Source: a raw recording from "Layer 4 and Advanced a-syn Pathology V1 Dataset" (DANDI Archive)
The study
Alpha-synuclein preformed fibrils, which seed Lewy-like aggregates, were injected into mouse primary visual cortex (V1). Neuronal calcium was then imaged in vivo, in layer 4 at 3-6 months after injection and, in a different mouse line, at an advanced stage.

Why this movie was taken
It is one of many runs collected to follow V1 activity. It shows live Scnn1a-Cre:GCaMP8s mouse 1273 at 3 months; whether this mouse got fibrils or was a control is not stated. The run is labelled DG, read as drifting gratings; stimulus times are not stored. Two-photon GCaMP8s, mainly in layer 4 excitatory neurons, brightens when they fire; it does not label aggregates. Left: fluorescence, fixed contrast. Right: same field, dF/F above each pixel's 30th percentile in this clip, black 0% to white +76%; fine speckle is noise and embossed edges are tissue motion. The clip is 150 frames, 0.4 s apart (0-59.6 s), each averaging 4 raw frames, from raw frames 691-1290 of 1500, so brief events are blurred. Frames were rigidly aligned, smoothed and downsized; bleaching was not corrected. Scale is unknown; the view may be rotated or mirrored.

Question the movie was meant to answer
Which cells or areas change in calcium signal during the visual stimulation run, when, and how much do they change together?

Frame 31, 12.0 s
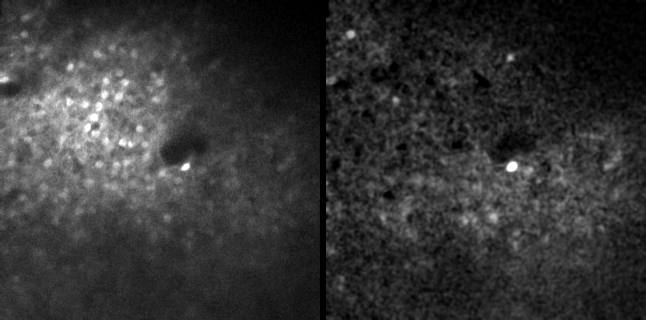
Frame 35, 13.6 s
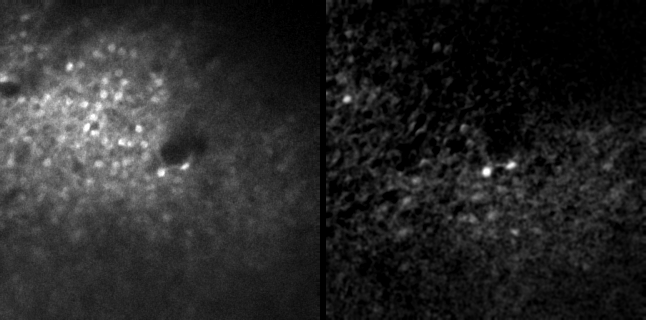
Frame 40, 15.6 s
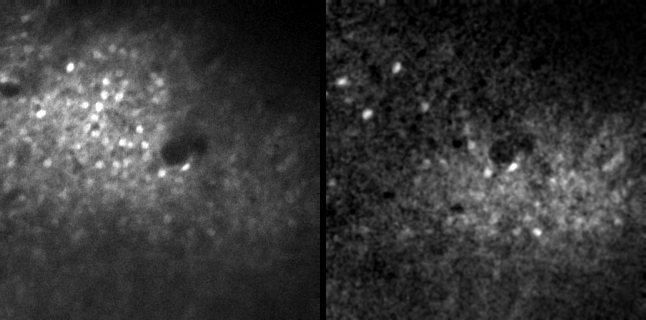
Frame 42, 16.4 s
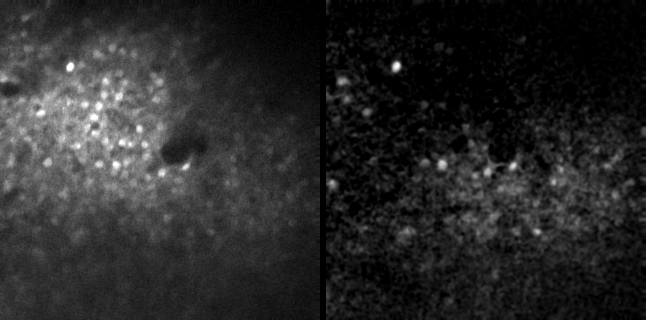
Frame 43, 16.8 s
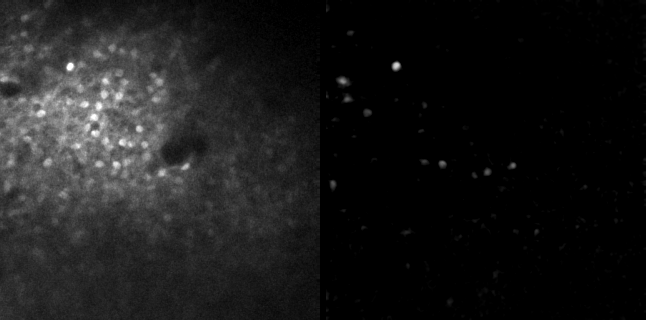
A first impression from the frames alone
A sharply bounded neuropil territory switches on and off as a unit. Seen: the same region brightens at 12.0-16.4, 50.4-52.0 and 58.8-59.6 s with a similar oblique upper border, and several somata inside join. The dense upper cluster hardly follows, and outlines mostly stay sharp. The territory does not match the brightest labelled cluster, so indicator density alone does not explain it. Inference: the border could be retinotopic, a change of cortical area or layer across a tilted plane, or the arbor of a shared input. A full-field grating would not by itself predict so local a response. Haemodynamic or focus effects remain possible.

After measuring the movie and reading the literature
A patch of visual cortex activates in bouts
In one minute of one recording, one side of the imaged patch of mouse visual cortex brightened together by about 20-34% in three bouts, with a minority of its cells joining, while neighbouring tissue hardly changed once a whole-field fluctuation was removed; what drives it could not be tested, and it was not seen in five other recordings of different fields.

What drives this event is untested. Stimulus times, retinotopy and running are not recorded, and the one substitute test came out against stimulus drive: the territory's onsets and offsets do not lock to a putative 4 s cycle (p 0.48 and 0.91, five and four events). A fluorescence reference is also missing, so a depth change cannot be excluded.

What is seen is a real regional rise. After removing a whole-field fluctuation (sd 6.4%), the tissue below and right of the vessel rises 20-34% in three bouts of one movie, at 12.0-16.4, 50.4-52.0 and 58.8-59.6 s, the last cut by the clip end. The upper right stays within 6.3%. Peaks are 19-33% with three other normalisers, and absolute fluorescence rises by 27-30 units against -0.1 in the upper right. Averaging or the percentile display cannot create that.

The title overstates it. The border is a slope, about 40-60 of 320 pixels at its cleanest, and its left edge moves. The first bout dips and recovers, and a lower-left block partly follows (r 0.49-0.59).

Cells join, but as a minority in the full list: 72 of 236 candidates inside against 12 of 247 outside, with 17 inside opposed. In a stricter list it is 46 of 79 against 3 of 125, falling to 23 of 79 when the background is divided rather than subtracted, still above shifted-time controls of at most 9%.

Motion is not the simplest reading. Fourteen off frames with equal or larger shift average 0.3%. But the territory does shift by half a pixel when on, its fine structure correlates less (0.931 against 0.98), and the vessel test is weak.

My best guess is neural activity (85%), with visual drive of part of the map (45%) only somewhat ahead of spontaneous or state-linked activity (35%). A 0.25 Hz whole-field peak occurs in five of five other movies, but separated drops support a 4 s period clearly in only two of the six movies, and the main movie fits 3.0 s best. An earlier stronger figure counted adjacent frames and is withdrawn.

No other movie has an event of this size (0 of 5; at most 2.4% of area against 20.5%), but none shows the same tissue. The nearest paper opened, PMC5519560, reports coherent grating-related neuropil in V1; PMC11861588 reports layer 4 clusters in the same driver line. Only a steep transition in one layer 4 movie is added. Nothing ties it to synuclein.

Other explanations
1) Spontaneous, running- or arousal-linked local activity (about 35%): no phase lock of the territory; motion-blurred frame 131 at the end of one bout; no running, pupil or eye record. 2) Focus or tissue motion (about 8%): for, territory dy is +0.43 px when on vs -0.04 off, high-pass correlation on-off 0.931 vs off-off 0.98, soma contrast slope 1.39 in the territory vs 0.93 in the cluster, vessel patch falls 0.978 to 0.937 through frames 126-131, and the patch test is weak since its lowest values are frames 46-51, outside the bouts; against, 14 off frames with equal or larger dy average 0.3% (max 4.7%), within-off r 0.08, vessel patch 0.965 on vs 0.973 off (sd 0.017), only 1 of 14 on frames below its 5th percentile. No calcium-insensitive channel, so axial motion is not excluded. 3) Haemodynamics (about 5%): dark vessel area shrinks with it (r -0.78, confounded by brightening surroundings); vessel core +5%; a fall of 19 points in 0.4 s argues against it. 4) Area border or layer change across a tilted plane: may set the border under any cause; untested. 5) Alpha-synuclein-related hyperactivity (under 3%): treatment unknown. 6) Shared input arbor: untestable here.

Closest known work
Nearest opened: PMC5519560 (passages), mouse V1 neuropil responding coherently to moving gratings, correlation falling gently over 200 um. Same: coherent V1 neuropil in a grating run. Differs: layer 2/3, known stimulus times, no steep regional transition described in the passages read. What is left as new: only a single-movie example of a steep regional transition in layer 4 neuropil, cause untested. PMC11861588 (opened, passages): ipsilateral-eye clusters in mouse V1 layer 4, confirmed in Scnn1a-Tg3-Cre mice; same layer and driver line, but defined by eye stimulation. PMC10409754 (opened, passages): responses bounded by the grating edge, in superior colliculus. PMC5370321 (opened, passages): retinotopically biased colour responses in V1. PMC11888233 (opened, passages): locomotion-modulated cell clusters in V1 layer 2/3, relevant to the state rival. PMC4974656 (not opened, abstract): weak clustering of tuning. PMC8643497 (not opened, abstract): cortical dysfunction in alpha-synucleinopathy.

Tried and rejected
Processing: the 30th-percentile panel could exaggerate dim regions, but linearised fluorescence shows the rise in absolute units. Averaging 4 raw frames blurs edges in time, so it cannot create a regional rise, but hides true onset speed, and can alias 1-2 Hz grating modulation; the dips within bout 1 may come from this (inference). Rigid alignment leaves local shifts and depth changes. The 60 s excerpt of a 150 s run cuts bout 3 and limits N; spatial smoothing widens the border slightly but is far below 40 px. Global division forces the cluster towards zero, so cluster flatness is partly by construction; the upper right is independent. Came out against: 4 s lock of the territory; simple phase average, 2.9-6.3%; field matching. Withdrawn: R 0.80 for whole-field drops. Discarded: fixed-threshold vessel area. ROIs are automated peaks, some not cells; outside, 44 of 247 are negatively correlated, partly a possible effect of dividing by the cluster.

